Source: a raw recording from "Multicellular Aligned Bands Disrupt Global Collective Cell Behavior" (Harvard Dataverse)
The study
The authors confine primary pig aortic valve interstitial cells to microcontact-printed circular collagen islands, nominally 400 µm across, on polyacrylamide gels of about 20 kPa, and study how the cells behave collectively. The archive holds daily images of untreated islands, 24 h time-lapses, and daily images of islands depleted of calcium with EDTA.

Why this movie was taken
It is one of several time-lapses of untreated islands, made to follow cells continuously rather than once a day. Cell type is inferred from the paper, as the files are unlabelled. Grey is phase contrast; red is the authors' overlay, inferred to be propidium iodide (nuclei of dead cells), which the paper says was applied at the start. Red brightness is uncalibrated and changes across the experiment, so fading does not show recovery or clearance. One island, 50 frames; 30 min per frame (about 24.5 h) and about 1 µm per pixel are inferred, not recorded. Culture age at the start is unknown and no stimulus is recorded. The crop follows the island; black margins lie outside the camera field and may hide part of it. Abrupt whole-frame focus or shading changes are artefacts. Grey was divided by each frame's median to reduce flicker.

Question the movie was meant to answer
How do the arrangement, shape and movement of cells in a confined island change, if at all, over about a day, and where is the dead-cell signal?

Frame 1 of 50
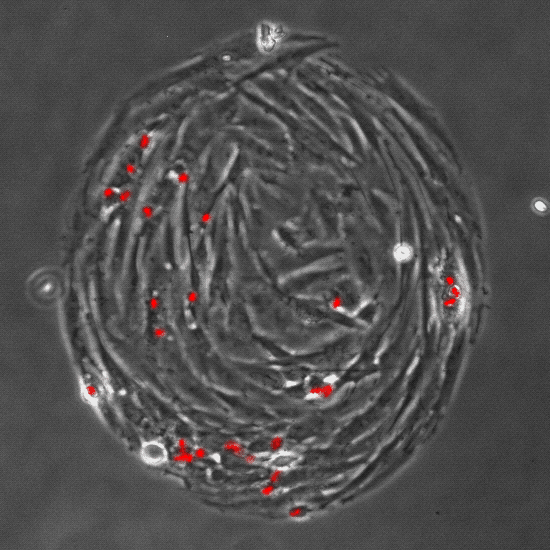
Aortic valve interstitial cells, the fibroblast-like cells that maintain valve matrix, fill this collagen island as a crowded sheet. Where the collagen ends they cannot adhere or spread, so the boundary constrains their shape and direction. In other confined spindle-cell cultures, cells align along such an edge and pass that alignment to neighbours through crowding, contact and actomyosin tension. A circle cannot be filled with concentric alignment without a defect somewhere inside, where orientations conflict. The movie asks whether that pattern holds, turns or breaks down over a day, and where cells die.

The island is already ordered at the start. Long, thin cells run around the rim, most clearly along the right and lower sides, while those in the left interior form roughly parallel streams. Toward the centre, cells are less coherently oriented, and some look broader and flatter.

Propidium iodide, which enters cells whose membranes have failed, marks nuclei mainly in the lower band, the left half and a right-hand rim cluster, with only one near the centre and almost none in the upper right. Several lie among phase-bright, shrunken material, consistent with dying cells. The rounded, unlabelled bodies could be dividing, detaching or dying cells. One frame cannot show movement.

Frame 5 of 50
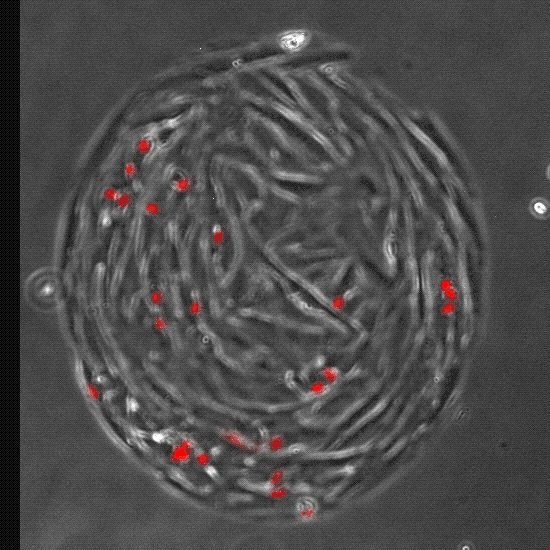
The living cells keep dividing and rearranging inside a rim order that hardly changes. Over about two hours, a cell near the upper-left rim rounds up, becomes a touching pair of bright round cells, then flattens back into the sheet. This is most simply a mitosis: the cell partly releases its adhesions and its daughters respread. The large round body at the lower-left rim also broke up and flattened early without becoming labelled, so it may have been dividing too. The round cell inside the right rim stayed round for most of the interval and then elongated, with no pair visible.

Rim cells remain circumferential, while the less aligned central cells reorient most; a long, thin cell now runs diagonally across the middle. The propidium iodide-marked nuclei are largely the same set, with no clear new deaths. Some left-interior nuclei shifted inconsistently, one by roughly 20 µm, probably carried by moving neighbours. This is local streaming, and not evidence of whole-island rotation.

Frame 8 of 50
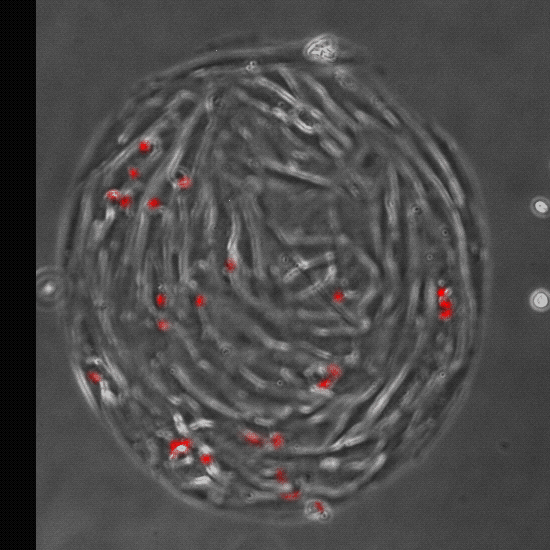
The rim keeps its circumferential order while the interior shears past itself in local streams. The clearest tracer is a propidium iodide-marked nucleus in the left interior, which moves roughly 30 µm toward the lower side in 1.5 h, keeping company with a bright, elongated cell. A dead cell cannot crawl, so it is probably being towed or pushed, or has been engulfed. Labelled nuclei along the bottom shift rightward, the left-rim one climbs and the right-rim cluster slips down. These directions conflict, so this is still not whole-island rotation.

The diagonal central cell was transient: it bends and is largely replaced by short, crossing cells, so the centre remains poorly aligned. Below and left of it, cells now form clearer arcs parallel to the rim.

In the upper interior, an unlabelled cell abruptly contracts and brightens, then flattens within about 30 min. Division is possible, but no clear daughter pair appears. No new labelled deaths are evident.

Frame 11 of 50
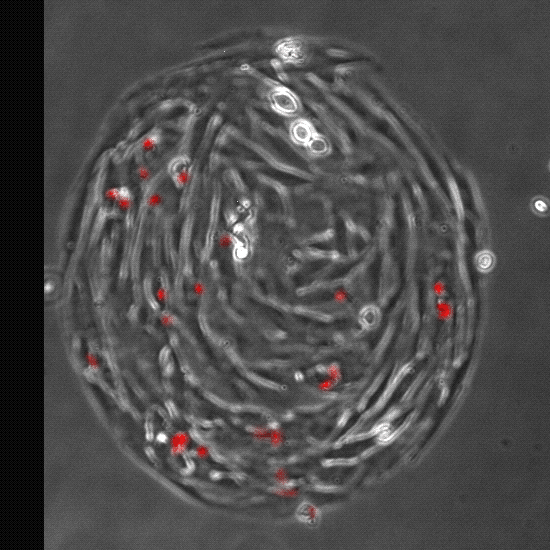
The island is still proliferating, and its new cells appear in line with the existing order. In the lower-right band, spindle cells round into a touching pair and a larger oval body, then mostly flatten within 30 min. In the upper interior, bright spindle cells round up, leaving an oval cell beside another touching pair. Both pairs look like daughters just after division and lie along the local cell direction. Long cells often divide along their long axis, which would add daughters without disrupting alignment.

In the left interior, the elongated companion cell apparently rounds up, then breaks into bright lobes. Blebbing division or apoptosis could explain this; it has no propidium iodide signal. The neighbouring dead nucleus reverses, moving roughly 25 µm back toward the upper side as rounding occurs. This favours towing by the retracting cell, and the nucleus stays outside the rounded body.

An unlabelled round cell that lay off the island at 3.5 h is against the right rim half an hour later and stays there, so it probably drifted in from the medium and is only loosely attached. Rim order persists and the centre remains crossed. The left-rim nucleus climbs while the right cluster barely moves, again without coherent rotation. No new labelled deaths appear.

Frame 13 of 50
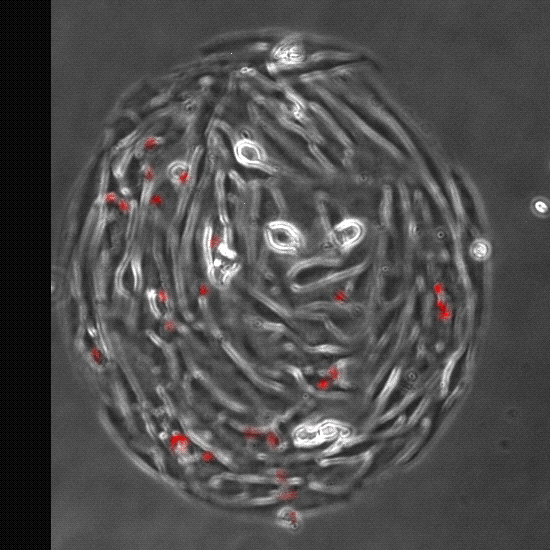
Several cells across the interior have entered a rounding phase, while the rim's circumferential order holds. In the upper interior, the cells that had rounded up cluster briefly and then respread as spindles along the local direction within about an hour, fitting completed divisions. New bright ovals then appear in the upper-left and upper-central interior, and a joined, multi-lobed body lies along the lower-right band. Each takes shape within 30 min; mitosis is probable, but only the lower-right body suggests daughters. The round cell inside the right rim flattens without a visible pair.

The blebbing cell in the left interior seems to respread and then contract again, which weakens apoptosis as an explanation. Its neighbouring propidium iodide-marked nucleus swings roughly 40 µm toward the lower side and back, so this cell probably drags it repeatedly. The nucleus now lies within or against the bright outline, so my earlier view that it stays outside is no longer secure; engulfment remains possible.

The centre remains disordered, with no clear new labelled deaths.

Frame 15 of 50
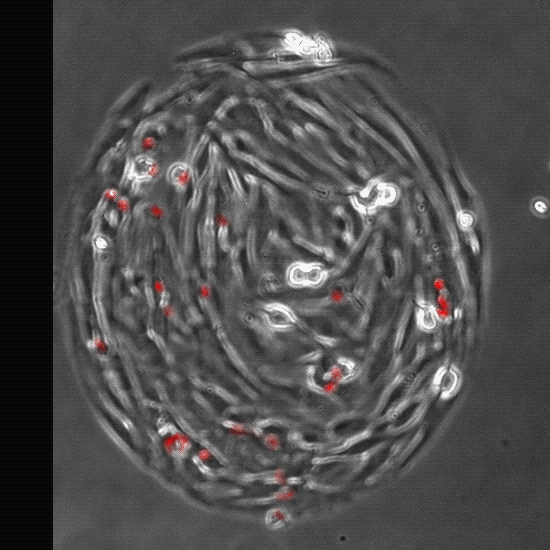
Cells near the centre are dividing almost in synchrony, though with only a few cells this may be coincidence. Two of the ovals I called probable mitoses become touching pairs within 30 min and have largely flattened by the next frame, which strongly supports division. Just below them, a long cell shortens into an oval and then pinches into a dumbbell, most simply cytokinesis, splitting roughly along the mother's former long axis. The three division axes differ, so these daughters are unlikely to align the crossed centre. Above and to the right, another spindle contracts into a lobed, two-part body within about an hour, probably one more division. The upper-interior oval instead respreads as a spindle with no visible pair, leaving its division unproven.

The blebbing left-interior cell flattens without gaining propidium iodide, further weakening apoptosis. Its neighbouring dead nucleus ends about 20 µm nearer the upper side, outside any rounded body, making engulfment less likely.

In the lower interior, a round cell forms against two already labelled nuclei, then becomes bright crescents around them; separating daughters or a contracting cell would fit. Rim order holds, with no clear new deaths.

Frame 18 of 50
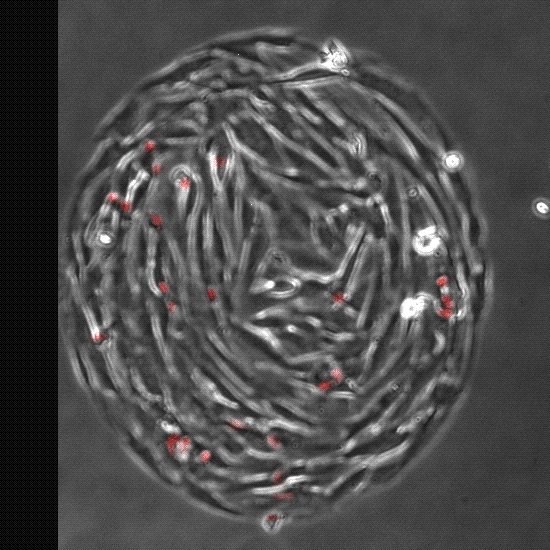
Division has spread into the right rim, where it adds cells without breaking circumferential order. The oval body at the lower right splits into a touching pair stacked roughly along the edge, and a second pair appears higher on the rim; both flatten within about 30 min, most simply completed mitoses. The central dumbbell's daughters start to respread at once, though one rounded body persists there, and the centre still holds crossing cells.

The left-interior dead nucleus climbs about 60 µm toward the upper side, fastest in the last half hour. A touching pair of round cells appears above it half an hour into this climb and respreads alongside it, and the nucleus ends cupped between two bright spindles there. Respreading daughters may therefore carry it, along with spindles sliding on their shared axis; no cell is rounded against it during the fastest step, so retraction of a rounding neighbour is not enough.

The round cell that came to the right rim from outside travels about 60 µm up the edge while the nearby labelled cluster barely moves, so it is probably sliding over the sheet and says little about the sheet's own motion. Beside that cluster, an unlabelled cell spreads and recontracts; blebbing or division is possible. No new labelled deaths are clear.

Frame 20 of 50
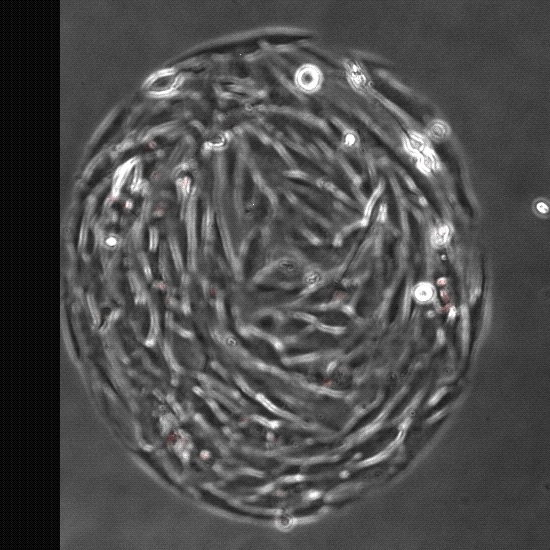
Another set of cells, now mostly at the rim, is rounding up. At the top a long spindle swells into a lens, then a large smooth sphere, within an hour. Another spindle takes a lens shape at the upper-left rim. Both fit entry into mitosis, but no daughters are visible yet. On the upper-right rim, a spindle contracts into a lobed double body along the edge, either a division or a contracting cell.

The blebbing body beside the right-hand labelled cluster becomes a smooth sphere, which favours mitotic rounding over death without proving it. A small bright sphere in the upper-right interior forms and persists, its fate unclear.

The round cell keeps climbing the right rim, about 35 µm, while the bright clump at the top slides the opposite way around the edge. Both are probably loosely attached and slide independently; the sheet beneath shows no net turn. Circumferential order holds and the centre remains crossed.

Propidium iodide dims across the whole island, so a new weakly labelled death could be missed.

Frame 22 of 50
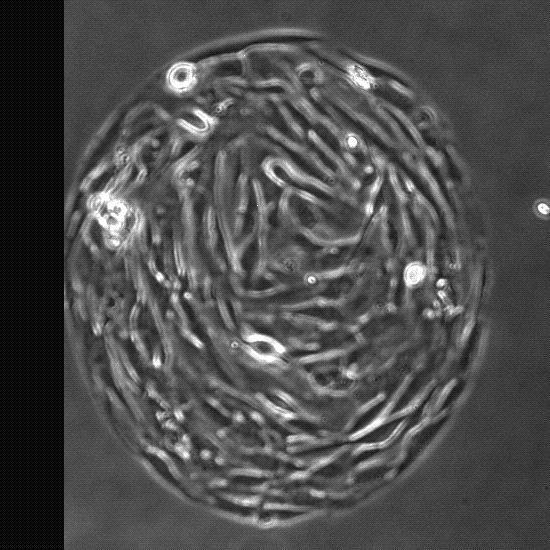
Mitotic rounding continues around the rim without breaking its circumferential order. The large sphere at the top becomes lobed within 30 min and has largely flattened by the next frame, which fits a completed division, although no separate daughters are clear. The upper-left lens stays long at first, then becomes a sphere within half an hour. The lobed body at the upper-right rim respreads along the edge.

In the lower-left interior, a spindle rounds and flattens again within an hour. A new lens forms below the centre, probably another cell entering mitosis. The smooth right-hand sphere deforms and then rounds again without a daughter pair, weakening my case for simple mitosis.

In the left interior, a bright elongated cell becomes a multi-lobed cluster that persists, so apoptotic blebbing is as plausible as several cells rounding together. Propidium iodide cannot settle this: its last traces have faded to nothing everywhere by 10 h, a loss of detection rather than clearance of dead nuclei. The centre remains poorly aligned.

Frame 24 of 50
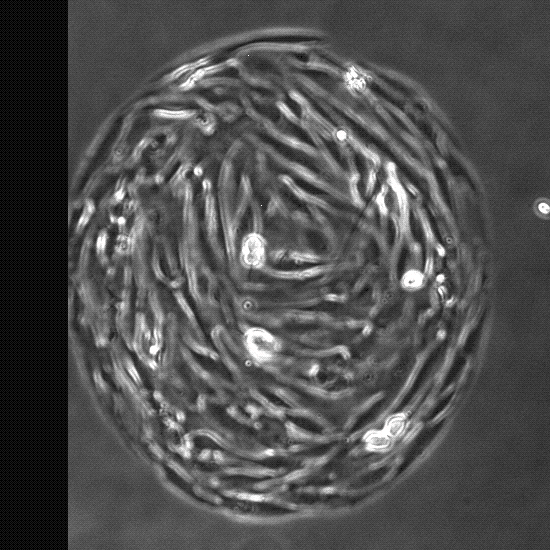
The island keeps proliferating, and at the rim daughters are laid down along the edge. The upper-left sphere pinches into a touching pair within 30 min, and bright spindles lie along the rim there in the next frame, confirming the mitosis I suspected. At the lower right, a spindle swells into a lens and then a two-lobed body, split along its former long axis within an hour; this is most simply cytokinesis. Near the centre, a long spindle apparently contracts within 30 min into a two-lobed oval, probably another division.

The lens below the centre rounds, then becomes irregular without clear daughters. The right-hand sphere stays rounded two hours on, too long for the brisk divisions elsewhere; mitotic delay or poor attachment is possible.

The left-interior cluster largely collapses within 30 min, leaving small bright bodies. Respreading or apoptotic fragmentation would fit, and propidium iodide remains undetectable.

Rim order holds. Around the centre, the crossing is less chaotic: streams on three sides now frame a sparser core and meet at sharp angles, suggesting that orientation conflict is concentrated there.

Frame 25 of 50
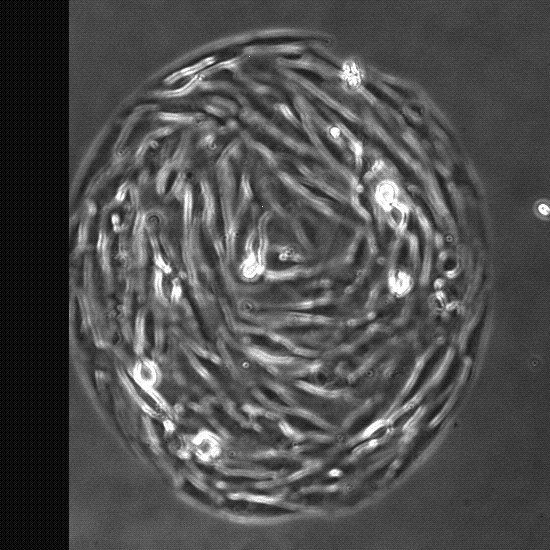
The dividing cells are respreading within half an hour, and at the rim they rejoin the existing order. At the lower right, the two-lobed body flattens into slender spindles side by side along the edge, strongly supporting the cytokinesis I inferred. The central oval becomes a smaller bright body with two long, thin extensions, probably daughters re-adhering, though one contracting cell is possible. The irregular cell below the centre flattens among spindles following the local arc; I cannot identify a daughter pair.

Other cells round up as these spread. In the upper-right interior, bright spindles give way to a sphere with a looped body against it. On the lower-left side, a sphere and a lobed body form; their setting among earlier labelled nuclei leaves apoptosis open as well as mitosis, and propidium iodide is still undetectable.

The persistent right-hand sphere turns lobed, without clear daughters. Rim order holds, and the central streams still meet at sharp angles, so this turnover has not resolved the orientation conflict.

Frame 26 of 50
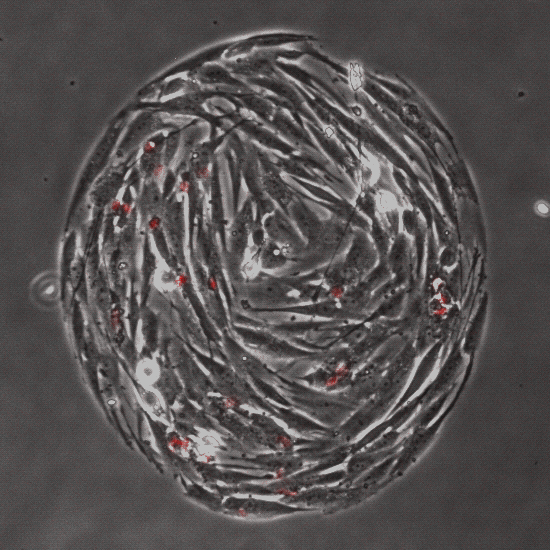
The dead nuclei were still there: propidium iodide is detectable again, mainly through the left half, the lower band and the right-rim cluster, with almost none in the upper right. This is broadly the starting pattern, so no new region of death is evident, but individual deaths during the gap cannot be excluded. The abrupt refocus limits fine comparison.

The smooth sphere at lower left remains unlabelled now that detection has returned. Its membrane is probably intact, favouring mitotic rounding, although early apoptosis is possible. The lobed body beside it borders labelled nuclei, so its fate remains unclear. In the left interior, a cell has contracted into a bright crescent-shaped body against a labelled nucleus. This is probably one of the other left-interior nuclei, because the one I had been following was last detected much nearer the upper side, where a labelled nucleus again lies.

The persistent right-hand sphere has flattened, which argues against death but shows no clear daughters. In the upper-right interior, two bright bodies now lie one above the other, possibly separating daughters. Rim cells remain circumferential, and broader cells still occupy the sparse core where streams meet at sharp angles.

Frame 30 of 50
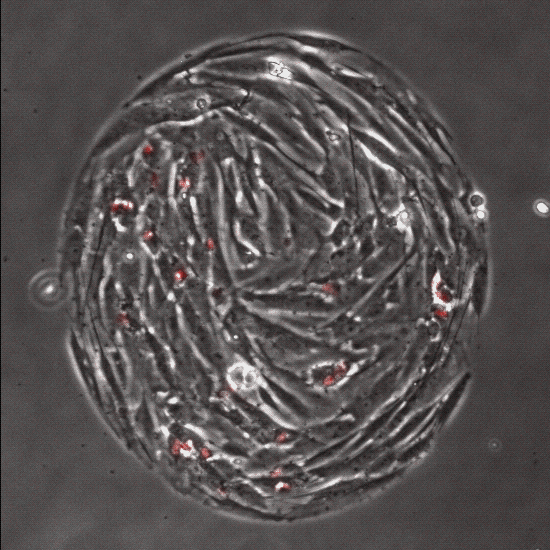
The sparse core is filling with elongated cells, so the orientation conflict is tightening rather than resolving. The rounded cell left of centre becomes a sphere and flattens within an hour; narrow cells parallel to the left stream then occupy that side of the core, possibly including its daughters. They still meet the lower arcs at a sharp angle.

Division probably drives much of the crowding. The lower-left sphere gives way to touching bright bodies, then respreads unlabelled, strongly favouring mitosis over apoptosis. Below the centre, a new sphere becomes a two-lobed body within 30 min, most simply cytokinesis. The upper-right bodies each round up and separate before flattening, so they may be two mitotic cells rather than the sister pair I suggested. Other cells round briefly at the lower-right rim and right interior.

One propidium iodide-marked nucleus climbs about 40 µm between left-interior spindles while a neighbour descends about 10 µm, so cells still shear past each other. Beneath this shear, the sheet as a whole has begun a weak anticlockwise turn, about 1° over the two hours. The top clump reverses and slides about 75 µm the same way along the rim, accelerating; it far outpaces the sheet, so it is probably loosely attached. No new deaths are clear.

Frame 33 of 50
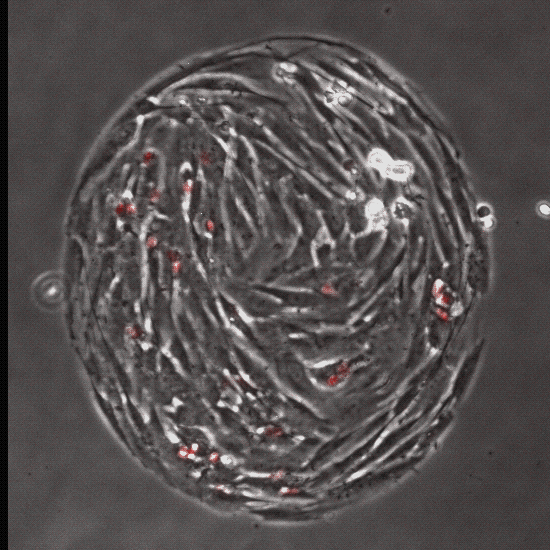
Division is now concentrated in the upper half of the island, adding cells without rewriting the existing streams. At the top, the spindle beneath the clump swells into a lens, becomes two touching spheres along the rim and has largely flattened 30 min later: a brisk mitosis. In the upper-right interior, one cell rounds into an oval and then a joined pair, most simply cytokinesis. A neighbouring sphere becomes a brighter body with branching extensions, either respreading or contracting, so its division is unproven. The two-lobed body below the centre flattens within 30 min, supporting the cytokinesis inferred earlier.

Diagonal spindles and the steep central stream now fan together above the core, so cells there conflict less sharply, but both still meet the lower arcs at an angle.

The clump turns back and slides about 65 µm clockwise along the rim, roughly 40 µm of it in the half hour when the cell beneath it becomes a pair, perhaps released by its rounding. Left-interior dead nuclei shift only locally, in opposing directions. No new labelled deaths are clear.

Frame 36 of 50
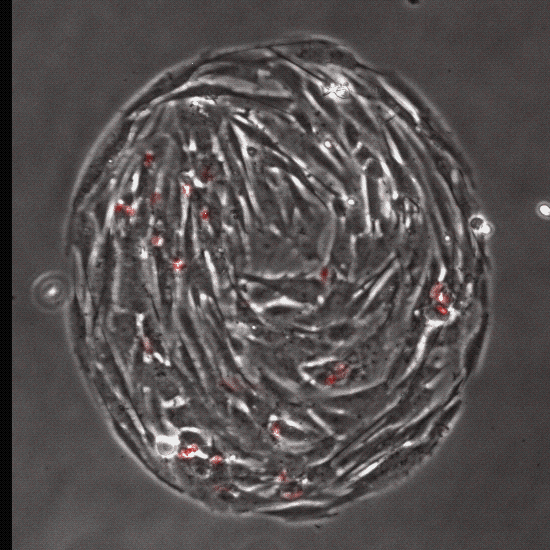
The upper-right dividing cells rejoin the sheet, while the core opens into a broad, flat patch instead of filling further. The joined pair loses its rounded form within 30 min, supporting cytokinesis. Its branched neighbour takes longer to respread, and an hour later short, steep spindles occupy that area. I still cannot assign two daughters to the branched cell.

At the core, the forked cell flattens into a leaf shape, and a straight cell border now separates the patch from the lower arcs. The steep streams end at this border, so the orientation conflict persists; the core filling I described earlier was temporary. The central labelled nucleus moves about 15 µm upward to the patch's lower corner, probably carried by its neighbours.

The top clump halts after the cell beneath it flattens, consistent with release during rounding. At the bottom rim, a spindle's end swells into a large unlabelled round body and has flattened again 30 min later, a brief rounding with no visible pair. Another unlabelled sphere appears at lower left within 30 min, either mitotic or a loosely attached cell. Rim order holds, left-interior nuclei shift in opposing directions, and no new deaths are clear.

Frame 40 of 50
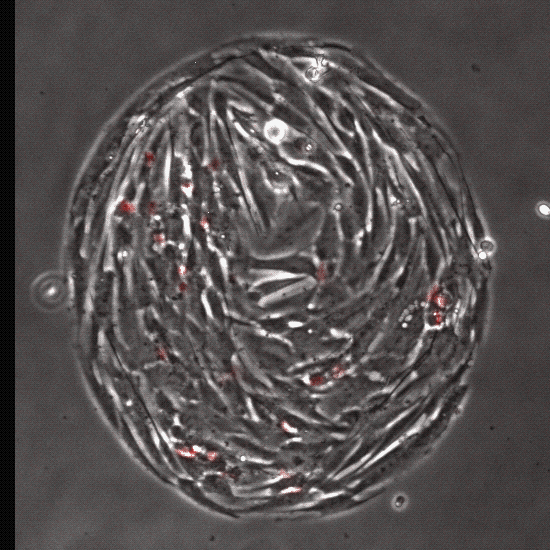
The core's orientation conflict persists while its flat patch changes shape. A ruffled edge sweeps in along the patch's upper side within 30 min, and by two hours the straight lower border has bowed into an arc. This could be one cell's broad, thin lamella or a gap with retracting borders; phase contrast cannot separate them. Beneath it, a bent cell gives way to two parallel spindles lying across the ends of the steep streams, probably crowded into the lower arcs.

The lower-left sphere becomes lobed and flattens unlabelled, favouring mitosis. A cell left of the core rounds and respreads within an hour or so; in the upper interior one sphere respreads and another forms nearby, possibly the same cell.

Bead-like bodies lie beside the right-hand labelled cluster, either vacuoles or apoptotic fragments. One left-interior propidium iodide spot separates into two, as overlapping nuclei or fragments would. A faint upper-interior signal is too weak to call a death. The sheet as a whole turns slowly anticlockwise, about 2° in two hours, mainly in its left half and middle belt. The top clump goes the same way and the right-rim body the other, so these loose bodies do not report the sheet's motion.

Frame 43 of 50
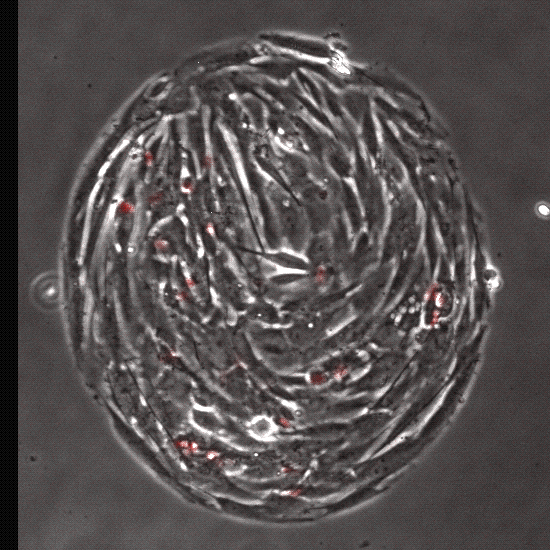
Cells are refilling the flat patch at the core, and the rim has loosened locally at the top. Beside the patch, an elongated cell bows into a loop and contracts into a bright, compact body within an hour. Half an hour later it is gone and steep spindles extend into the patch, probably including that cell or its daughters. The spindles crossing the lower border are squeezed into a wedge beside the central labelled nucleus, so the orientation conflict persists.

The upper-interior sphere becomes two-lobed within 30 min, then flattens, favouring cytokinesis. A new unlabelled sphere in the lower interior is probably entering mitosis.

In the last half hour, a top-rim spindle beside the clump bulges outside the former edge, perhaps losing adhesion. Elsewhere circumferential order holds. The clump and right-rim body now both slide clockwise, but the sheet beneath keeps turning anticlockwise, almost 2° in 1.5 h. Left-interior dead nuclei move oppositely or barely shift, so this slow turn is not rigid; cells still shear past one another within it. Weak propidium iodide signal on a small dark body right of the patch may mark a dead cell or fragment.

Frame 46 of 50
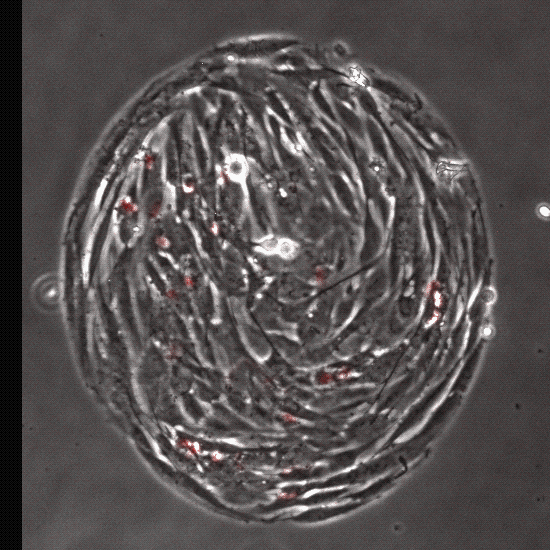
Cells bordering the core are now dividing, putting new cells where the orientations conflict. One of the cells wedged beside the central labelled nucleus shortens into a tailed sphere and, 30 min later, a two-lobed body, most simply cytokinesis. The long spindle leading toward it from the upper left then rounds at its upper end within 30 min, probably entering mitosis, while a thin trailing process keeps its old track. A labelled nucleus beside it shifts about 15 µm toward the rounding cell in that half hour, consistent with dead nuclei being towed by retracting neighbours.

An oval cell right of the central nucleus appears only briefly; a slender, curved spindle then sweeps beneath the core, perhaps that cell respreading. The steep and lower streams still cross here.

The lower-interior sphere flattens and its neighbour rounds and flattens in turn, both unlabelled, favouring mitosis. The beads beside the right-hand labelled cluster largely vanish without added signal, so they may have been vacuoles.

The bulging top-rim spindle lies back along the edge, so my suggested adhesion loss was at most transient. The top clump and right-rim bodies slide clockwise against the sheet, which still turns slowly anticlockwise, about 1°; most left-interior nuclei barely move. No new deaths are clear.

